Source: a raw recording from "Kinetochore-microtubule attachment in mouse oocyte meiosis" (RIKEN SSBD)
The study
The authors use live mouse oocytes to ask how the stability of kinetochore-microtubule attachments is regulated during meiosis I, and examine Aurora B/C kinase, PP2A-B56 phosphatase, BubR1, Cdk1 and the stretching of bivalents.

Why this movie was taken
It is one recording of a set comparing oocytes expressing mNeonGreen-Nsl1, PP2A-B56ε-mNeonGreen or PP2A-B56ε-mNeonGreen-Nsl1. Nsl1 is a kinetochore protein, so joining B56ε to it was presumably meant to place the phosphatase subunit at kinetochores (our inference). The file name lists the two Nsl1 constructs, but which one this oocyte had is not recorded. Left: fluorescence, maximum projection of 17 planes 1.5 µm apart; green, the mNeonGreen fusion; magenta, H2B-mCherry (chromosomes). Right: transmitted light, middle plane only. 60 frames about 15.1 min apart, 0 to 891.3 min; field 30 µm. Stage at the first frame and any drug treatment are not recorded. Whole-field jumps are probably microscope re-centring. Images are smoothed, gamma 0.8, with one fixed contrast per channel; bleaching is uncorrected, so weak signal may be mostly background. Projection hides depth, microtubules are not labelled, and fast events fall between frames.

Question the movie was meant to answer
How do the chromosomes and the green fusion behave over time in this oocyte, and does that depend on which fusion is expressed?

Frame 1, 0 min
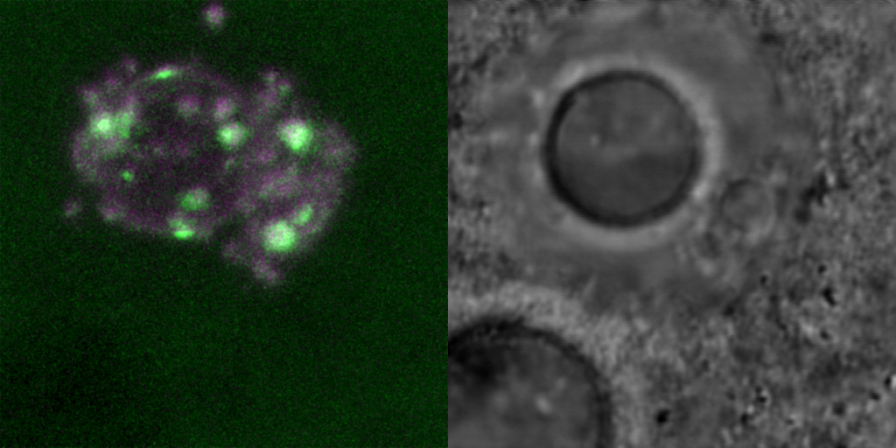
This mouse oocyte is still arrested in prophase I, its germinal vesicle intact. Transmitted light shows a smooth nucleoplasm about 20 µm across within granular cytoplasm, holding a nucleolus about 10 µm wide and a smaller one beside it. H2B-mCherry shows decondensed chromatin: a shell around the large nucleolus, extending over the neighbouring nucleoplasm, with no separate bivalents yet. The mNeonGreen fusion is concentrated in several foci, most on dense chromatin and some flattened against the nucleolus. These are probably chromocentres, where the near-terminal centromeres of mouse chromosomes cluster, so the fusion appears to be at centromeres before any spindle exists. Either Nsl1 construct could give this pattern.

Normally, rising Cdk1 activity breaks down the nuclear envelope, the chromatin condenses into 20 bivalents, and a spindle assembles without centrosomes. Aurora B/C phosphorylates outer kinetochore proteins and keeps microtubule attachments unstable; PP2A-B56, recruited by BubR1, opposes it. Stable attachments to opposite poles stretch bivalents, and anaphase I then separates homologues. Holding B56ε at kinetochores through Nsl1 should test whether extra phosphatase stabilises attachments too early. Here the informative readouts are how long the fusion stays on kinetochores and whether chromosomes align, stretch and segregate.

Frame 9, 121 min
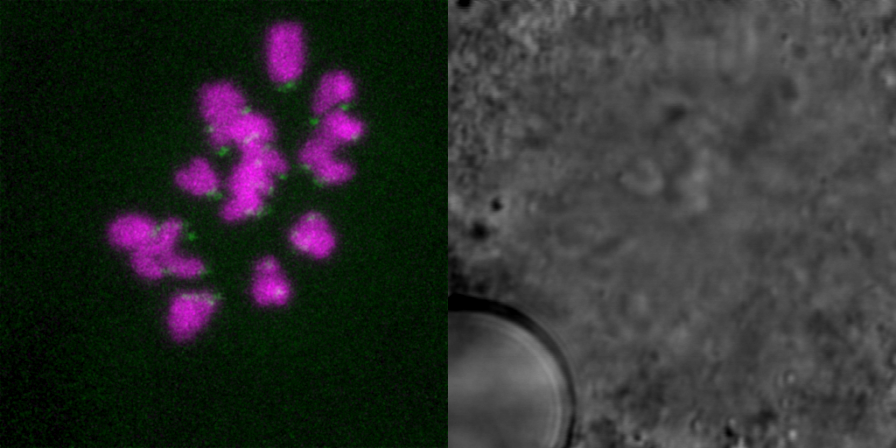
The oocyte has resumed meiosis and is now in prometaphase I. At 45 min the germinal vesicle was still intact, although its chromatin was drawing into threads. By 60 min the nucleolus and clear nucleoplasm were gone, so nuclear envelope breakdown fell within that interval, presumably driven by rising Cdk1 activity. The chromatin first gathered into one tangled mass, then compacted and separated into stubby bodies spread over about 20 µm by 106 min, several still overlapping in projection.

The fusion's large chromocentre foci have given way to many small, much dimmer puncta, as expected if clustered centromeres dispersed to individual kinetochores. Dilution into the cytoplasm, or release from heterochromatin, may also contribute. Many puncta at the outer chromosomes face the centre of the group, with arms pointing outward. This resembles the prometaphase belt described in mouse oocytes, where chromosomes ring a growing microtubule mass, probably the case here. No metaphase plate or clear bivalent stretching is visible yet, so the construct remains unresolved.

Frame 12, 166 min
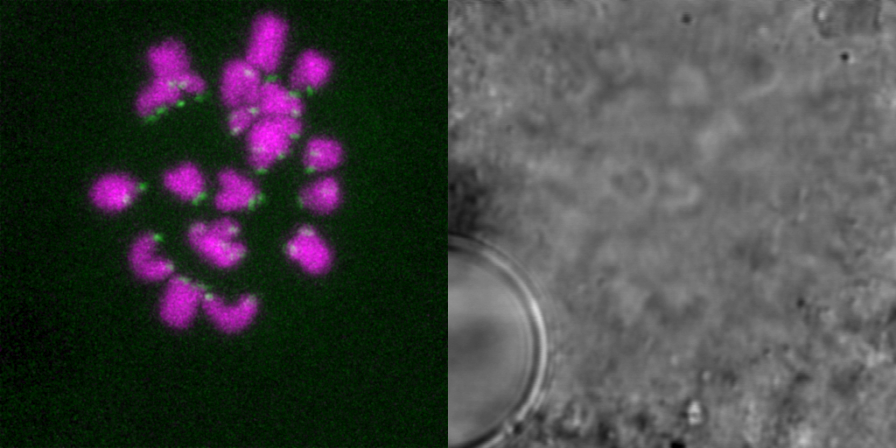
The oocyte remains in prometaphase I, about 1.75–2 h after envelope breakdown, and its bivalents are spreading into a more open arrangement without biorienting. Overlapping clusters separate progressively into individual bodies, and the group widens from about 13 to 17 µm while staying roughly 21 µm long, so outward movement accompanies the local sorting. Some overlap persists in projection. Spread of this kind fits chromosomes being carried along the surface of a growing spindle, as described for mouse oocytes (PMC12457643).

The fusion now marks more discrete puncta at chromosome edges, consistent with individual kinetochores, and the puncta strengthen while H2B stays nearly constant, as if more fusion is loading. Many still face the interior of the group, strengthening the belt interpretation, although some central chromosomes are oriented differently. One peripheral bivalent is bent into a C with a punctum at each tip: the homologues are probably joined by a distal chiasma, with both kinetochores drawn toward the same unlabelled microtubule mass.

Such bending fits lateral or unstable attachments, which Aurora B/C would favour, but tension is not measured here. No plate or sustained stretching has appeared, so early stabilisation is not evident and the construct remains unresolved.

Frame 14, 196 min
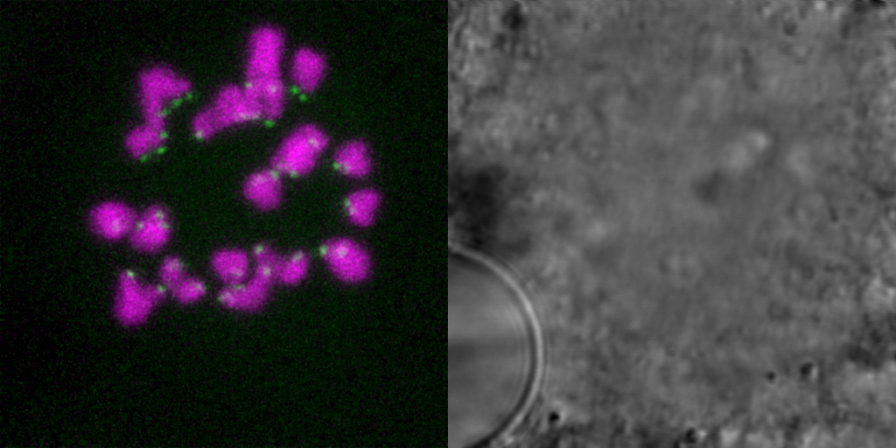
The bivalents are opening into a clearer ring, so the oocyte is still in prometaphase I, about 2.3–2.5 h after envelope breakdown. Several bivalents that lay inside the group have shifted outward: by 196 min those on one side have settled into an arc, leaving a broad chromosome-poor interior with only a small cluster partly within it. The group has widened further, from about 17 to 20 µm, while keeping its length, so the expansion already under way continues alongside local sorting.

Most puncta of the fusion on the outer bivalents still face this interior, often in short rows, with the arms outward. This strengthens the belt reading: a growing microtubule mass probably fills the gap, pushing arms to its surface while kinetochores engage its sides. Rotation of the group could also make the ring more obvious in projection.

The kinetochore puncta are now about 40% stronger than at 121 min while the diffuse signal fades and H2B hardly changes, so the fusion is probably accumulating on kinetochores from the cytoplasmic pool; bleaching or imaging depth could also contribute to the fading. No plate or sustained stretching shows established biorientation, and the construct remains unresolved.

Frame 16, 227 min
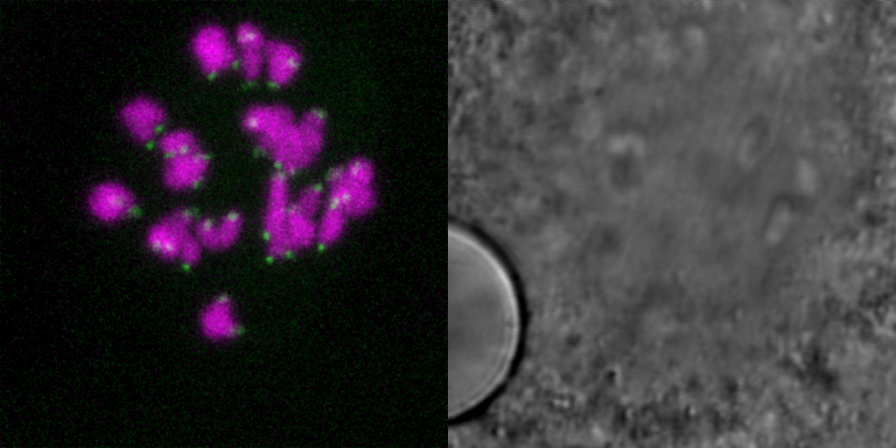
The oocyte is still in prometaphase I, about 2.8–3 h after envelope breakdown, but a few bivalents may be starting to biorient as the belt loses its ring form. By 211 min, several bivalents on one side had become narrow, roughly parallel bodies. By 227 min, one is about 6 µm long with fusion puncta near both ends, and a neighbour looks similar. Kinetochores pulled toward opposite poles would produce this shape, so the unlabelled microtubule mass is probably becoming bipolar. Overlapping bivalents in projection could mimic it, and one time point does not show that the stretch is stable.

Behaviour is uneven across the set. Many outer bivalents still turn their puncta inward, one is bent with a punctum on each arm, and another lies about 5 µm from its nearest neighbour, so there is no plate. The group keeps its overall span while its interior fills unevenly, by chromosome movement or by rotation of the whole group. The fusion persists on kinetochores, and the construct remains unresolved.

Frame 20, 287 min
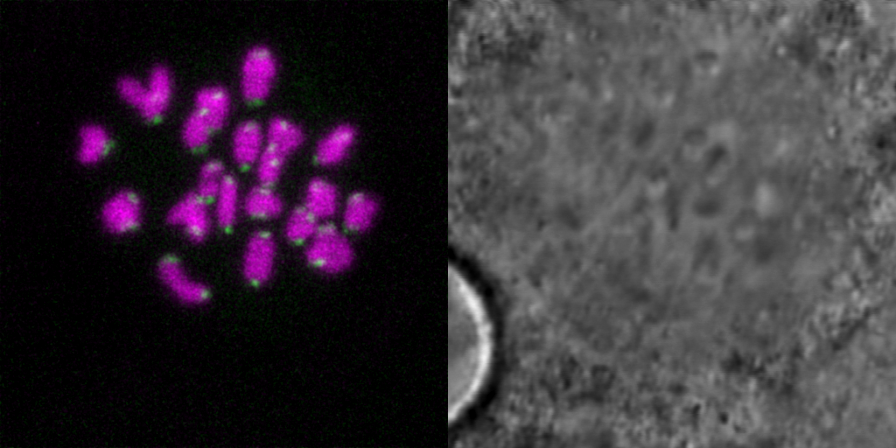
The oocyte's spindle has probably become bipolar, and many bivalents are now biorienting, about 3.8–4 h after envelope breakdown. From 257 min, and clearly by 272 min, individual bivalents emerge as short rods with fusion puncta at opposite ends, their long axes roughly parallel. Different bivalents show this in successive frames, which random overlap or rotation would not easily explain. It strengthens the earlier hint of biorientation, although the 6 µm body at 227 min may have included overlap, since clear rods now measure only about 4 µm, so stretching is modest.

The outlying bivalent has rejoined the group, which shortens along the shared axis from about 21 to 17 µm. Rods still sit at different levels, so no plate has formed. Two bivalents on one side keep both puncta facing inward, and another stays bent, so attachment correction is probably incomplete. The fusion remains on kinetochores; this timing alone does not identify the construct.

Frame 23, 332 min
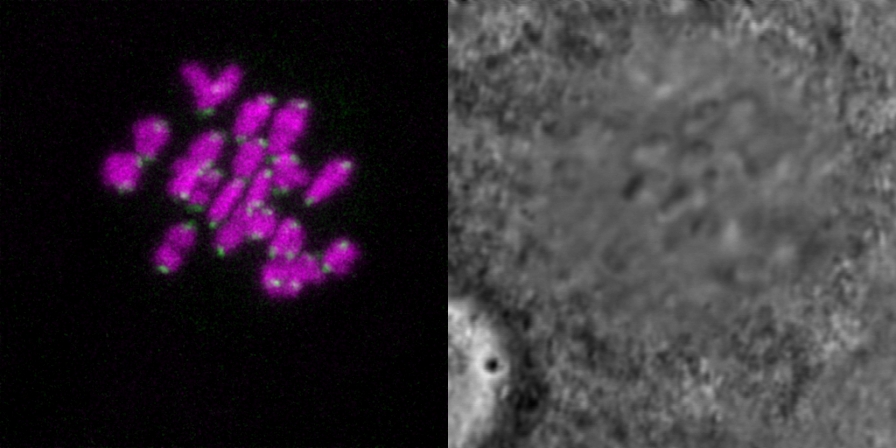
Biorientation has spread to most bivalents, so the oocyte is in late prometaphase I, about 4.5-4.8 h after envelope breakdown. The C-shaped bivalent was replaced by 302 min by a straight rod with fusion puncta at both ends, as if one kinetochore exchanged its attachment for one to the opposite pole. The two side bivalents whose puncta faced inward also show roughly opposed puncta by 317-332 min, so correction is probably nearing completion. A persistent V-shaped bivalent has its puncta near the vertex, so its splayed arms probably reflect chiasma position rather than faulty attachment.

The rods' shared axis turns by roughly 25-30°, suggesting that one bipolar spindle rotated, although the whole oocyte may have turned. The group shortens along this axis to about 14 µm, but staggered rods still form no tight plate. Clear rods keep puncta about 3.3-3.9 µm apart, so tension is probably established without marked further stretching. The fusion stays on kinetochores, and the construct remains unresolved.

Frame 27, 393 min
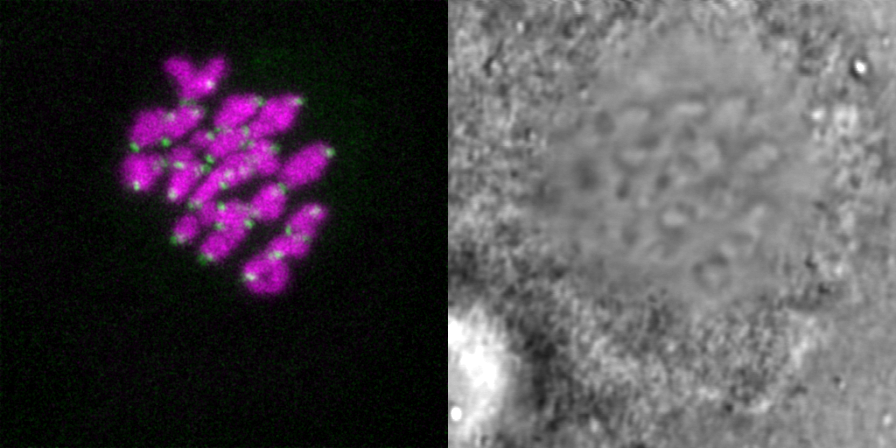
The oocyte is congressing its bioriented bivalents toward the spindle equator, so it remains in late prometaphase I, about 5.5–5.8 h after envelope breakdown. Outlying bivalents on one side join the others by 393 min, and the group shortens along the spindle axis from about 14 to 12–13 µm while staying about 17 µm across it. Rods still overlap at two or three levels, so no tight plate exists.

The shared axis turns by another 20–25°. The V-shaped bivalent's two puncta turn with it, which supports normal biorientation despite its splayed arms. A bivalent at the group's edge shows a central gap, probably a ring held by two chiasmata, and by 393 min its puncta also lie along the axis.

A clear peripheral rod keeps its puncta 3.5–4 µm apart, so tension is probably being maintained rather than rising. The fusion persists on kinetochores and homologues stay joined; the construct remains unresolved.

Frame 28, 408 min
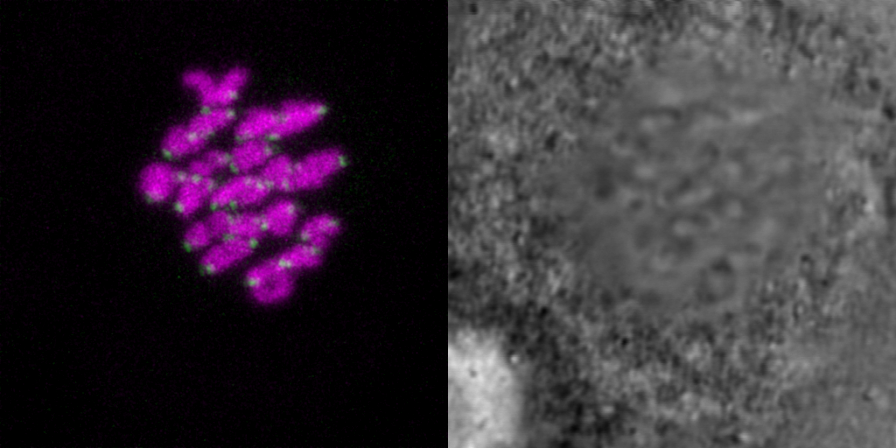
The oocyte is holding its bivalents bioriented without drawing them closer to the spindle equator, so it remains in late prometaphase I, about 5.8–6 h after envelope breakdown. Bivalents still lie staggered at two or three levels, two of them nearly end to end, and the group spans about 13–14 µm along the spindle axis. The earlier shortening has paused, at least over this interval.

The shared axis turns by about another 10°. Peripheral rods and the V-shaped and ring bivalents keep their puncta roughly aligned with it, as expected if one spindle, or the whole oocyte, carries attached chromosomes around. Clear rods still hold their puncta about 3.6–4 µm apart, so there is no sign of rising tension or of homologues separating.

The fusion stays at kinetochores without real loss: the 393 min image was brighter in every channel, transmitted light included, and by 408 min the puncta are back near their previous level. Persistent biorientation without a tight plate does not identify the construct.

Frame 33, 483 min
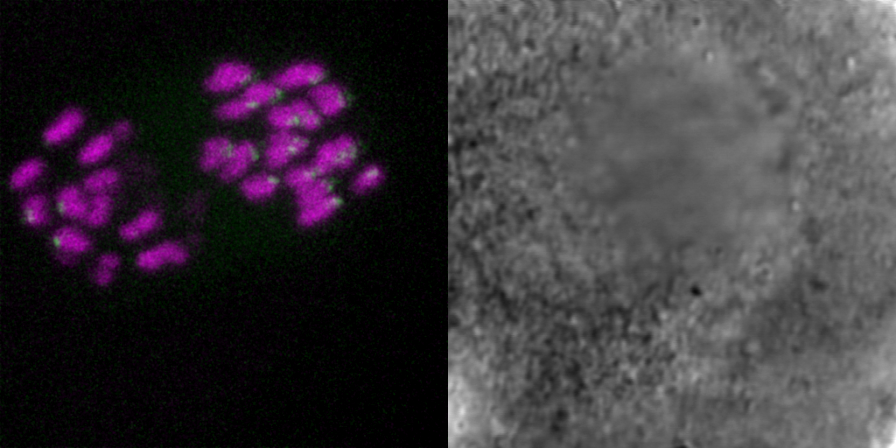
The oocyte has entered anaphase I, separating its homologues about 6.8–7.3 h after envelope breakdown. Through 468 min bivalents stay joined and bioriented, packing slightly closer, with puncta about 3–4.5 µm apart and no marked stretching; by 483 min there are two sets, centred roughly 14 µm apart along the former rod axis. Presumably APC/C activity released separase to cleave arm cohesin, resolving the chiasmata. Many visible fusion puncta lie on the poleward sides, as expected if kinetochores lead.

One set overlies the clear spindle zone in transmitted light, but the other lies over granular cytoplasm and shows fewer, dimmer chromosomes, so the spindle is probably tilted in depth. Equal segregation therefore cannot be judged, and faint H2B between the sets could be lagging or out-of-focus chromatin. Separation began from a loose plate, still about 13 µm deep along the axis.

The puncta lose roughly 40% of their local contrast between 468 and 483 min, considerably more than H2B dims. Other oocytes of this set also lose punctate signal around anaphase I, so partial release from kinetochores is likely, with depth adding to it. The fusion did not prevent segregation; the construct remains unresolved.

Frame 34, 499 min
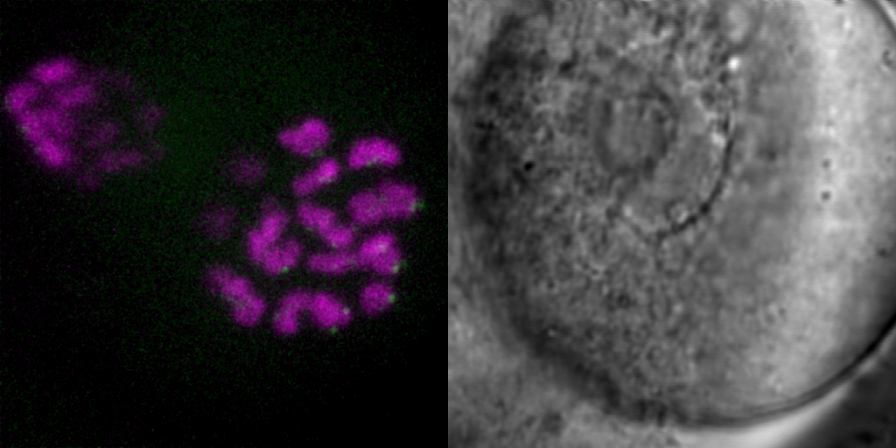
The oocyte continues anaphase I and probably reaches late anaphase, with its two homologue sets now centred about 18 µm apart, against roughly 14 µm at 483 min. The spindle axis also turns by about 40° in projection. A changing tilt could therefore account for some of this, but spindle elongation probably contributes. The far set gathers into a dim cluster, perhaps as its chromosomes converge on the pole, though it may be viewed partly end-on. In the nearer set, several compact bodies now look bent or U-shaped, consistent with dyads whose arms splay once arm cohesin is lost.

Transmitted light now shows a curved boundary between the sets and smooth, granule-poor cytoplasm around the nearer one. This could be the forming polar body and its furrow, but the imaging plane evidently shifted, so completed cytokinesis is not shown.

Fewer fusion puncta remain, mainly on the poleward side, which suggests further release from kinetochores, or depth-related dimming. Faint H2B between the sets leaves lagging chromosomes possible, and the construct remains unresolved.

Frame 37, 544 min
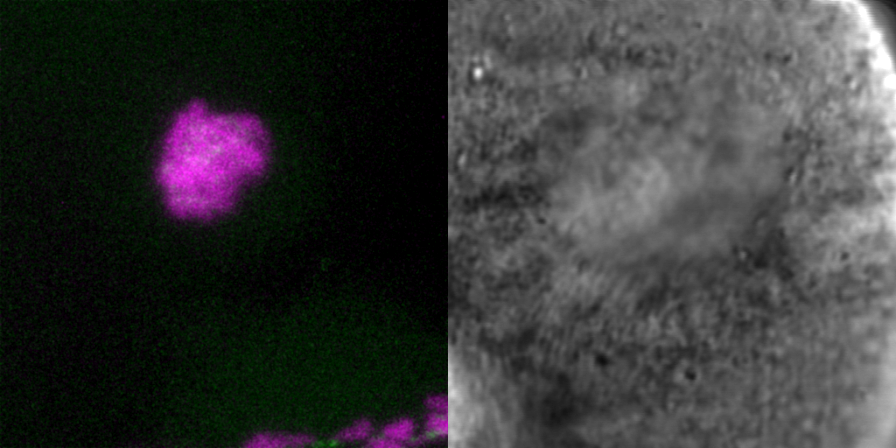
The oocyte is completing its first meiotic division and is probably entering meiosis II, about 8.1–8.3 h after envelope breakdown. By 514 min the homologue sets are about 26 µm apart, with no H2B visible between them, which argues against persistent lagging chromosomes. At 529 min a cleft runs from a notch in the cell surface between the sets, so a furrow is dividing the granular cytoplasm from the smoother part, although abscission is not shown.

The sets then behave differently. The set in granular cytoplasm packs into a mass about 8 µm across within a granule-poor zone, possibly a forming meiosis II spindle. The other, probably in the polar body, keeps distinct dyads in a curved array, some displaced inward by 529 min; by 544 min most has left the field.

Puncta of the fusion are visible on that array, and weaker signal persists over the compact mass. They stay far below their level on bivalents before anaphase even though H2B is now brighter than before, so depth alone does not explain the loss: the fusion has probably left kinetochores partly at meiosis I exit, without leaving completely. Crowding hides puncta in the compact mass. The construct remains unresolved.

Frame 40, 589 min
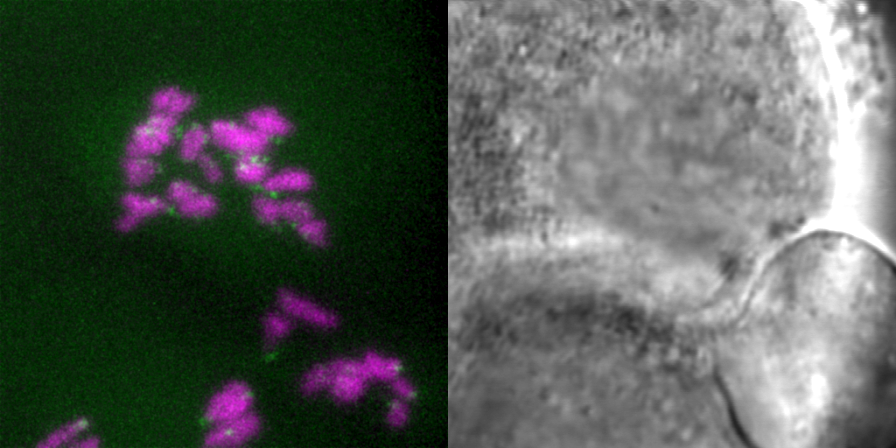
The oocyte has entered prometaphase II, about 8.8–9 h after envelope breakdown, unpacking its compact chromosome mass. By 559 min the edges loosen, by 574 min dyads spread into an elongated group, and by 589 min separate bodies form an open arrangement about 14 by 11 µm, against 8 µm at 544 min. Renewed Cdk1 activity has probably let a meiosis II spindle start assembling; the surrounding granule-poor zone fits this, and several fusion puncta face the group's interior, recalling the meiosis I belt. Punctate signal about doubles between 544 and 589 min while H2B dims and diffuse fusion rises, so the fusion is probably reloading onto kinetochores, although unpacking also makes puncta easier to resolve.

Cytokinesis looks advanced: a boundary now crosses the field, with low diffuse fusion signal along it, although abscission is unproven. The other homologue set remains condensed and spreads over at least 25 µm, apparently across a granular compartment and a rounded smooth body. My "probably polar body" is therefore less secure; this product may be unusually large or fragmented, though projection could mislead. The construct remains unresolved.

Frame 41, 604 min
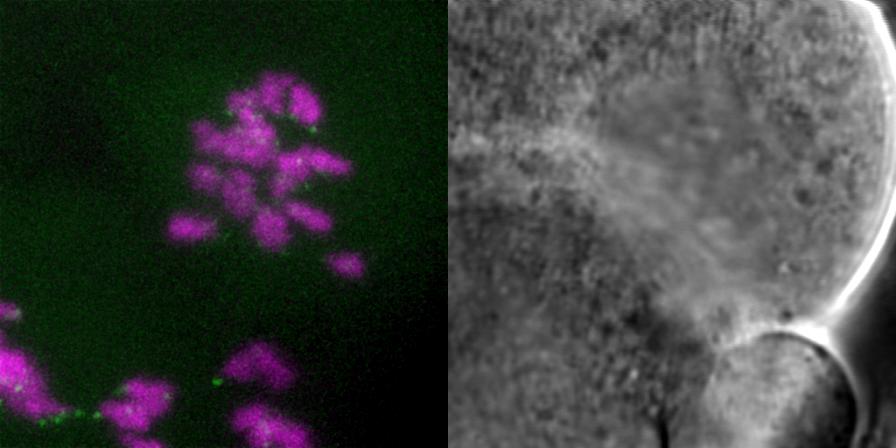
The oocyte remains in prometaphase II, about 9–9.3 h after envelope breakdown, and its dyads are still moving individually. The open interior seen at 589 min has largely filled with short, separate bodies pointing in different directions, while the group, outliers included, broadens from about 11 to 13 µm at a nearly constant length of 14 µm. Two dyads lie apart at its edge and no plate has formed, so the probable meiosis II spindle has not visibly aligned them; a change in viewing angle could also have closed the gap. Transmitted light still shows a granule-poor zone here.

The sister product stays condensed. It now shows a row of fusion puncta, about 4 µm long, linking two chromatin masses, and a punctum just off another. These may be kinetochores pulled beyond the bulk chromatin, or detached fusion aggregates.

That product's granular compartment now fills much of the field below the boundary, strengthening the suspicion of an unusually large division product, although its full size is not visible. The construct remains unresolved.

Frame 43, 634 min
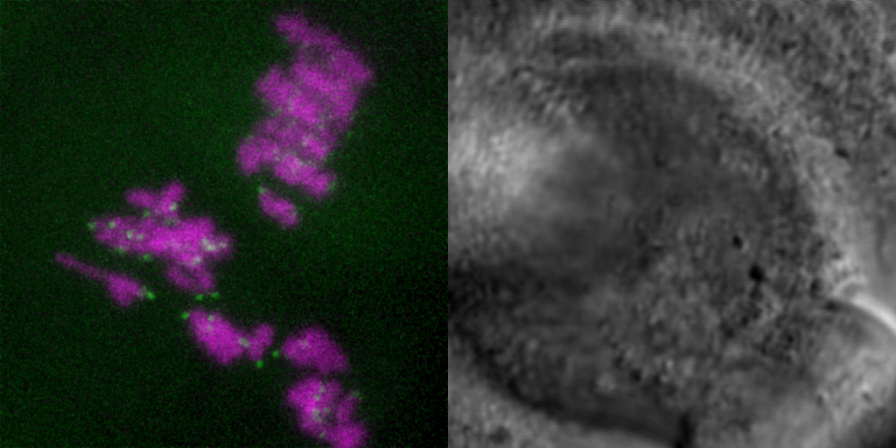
The oocyte is drawing its dyads toward a plate, so it is probably in late prometaphase II, about 9.5-9.8 h after envelope breakdown. The group narrows by 619 min and by 634 min forms a slanted band about 13 µm long and 6-7 µm wide, in which many dyads lie crosswise. Opposing kinetochore pulls on a bipolar meiosis II spindle would produce this, although rotation could show the group more edge-on. One dyad still lies just off one end, so alignment looks incomplete.

The sister product keeps condensed chromatin in several masses. Fusion puncta persist in the gaps between them, and a stretched chromosome carries a punctum on its broad end and a thin tail about 3 µm long behind it. This favours kinetochores under pull over free aggregates, probably by residual microtubules. Puncta look clearer here than in the aligned band, perhaps because of depth.

Transmitted light now shows both edges of a compartment roughly 25 µm across around these masses, making an unusually large polar body more likely. The construct remains unresolved.

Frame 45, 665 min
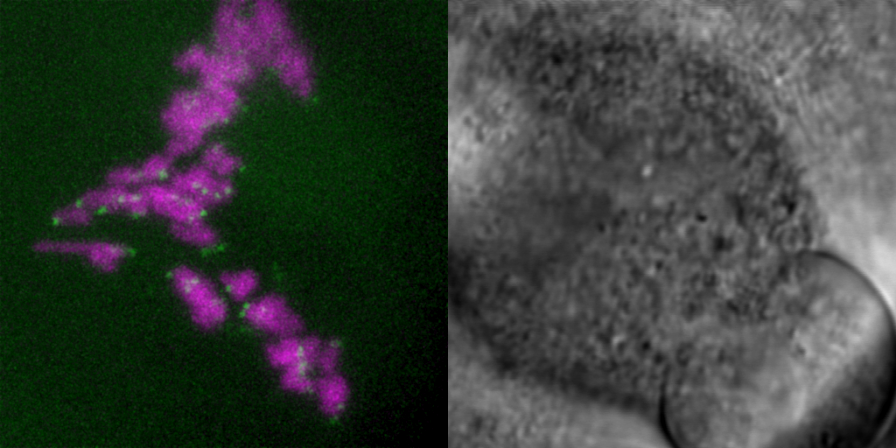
The oocyte has not consolidated its meiosis II plate, so it remains in prometaphase II, about 10-10.3 h after envelope breakdown. The dyad outlying at 634 min is no longer separate at 650 min and has probably joined the group. By 665 min, however, the band has opened into a bent, irregular array with an arm about 4 µm long. My "late prometaphase II" at 634 min was therefore too firm: alignment may have been transient or partly a viewing effect, and part of the group now lies outside the field.

The sister product's largest chromatin mass lengthens from about 9.5 to 12 µm, drawing out a taper with a fusion punctum at its tip. Another chromosome keeps its thin tail while turning. A close pair of puncta persists just off a chromosome end, probably sister kinetochores under lasting pull.

The two sets now touch in projection and both overlie the granular compartment, so their separation into different products is less certain. The construct remains unresolved.

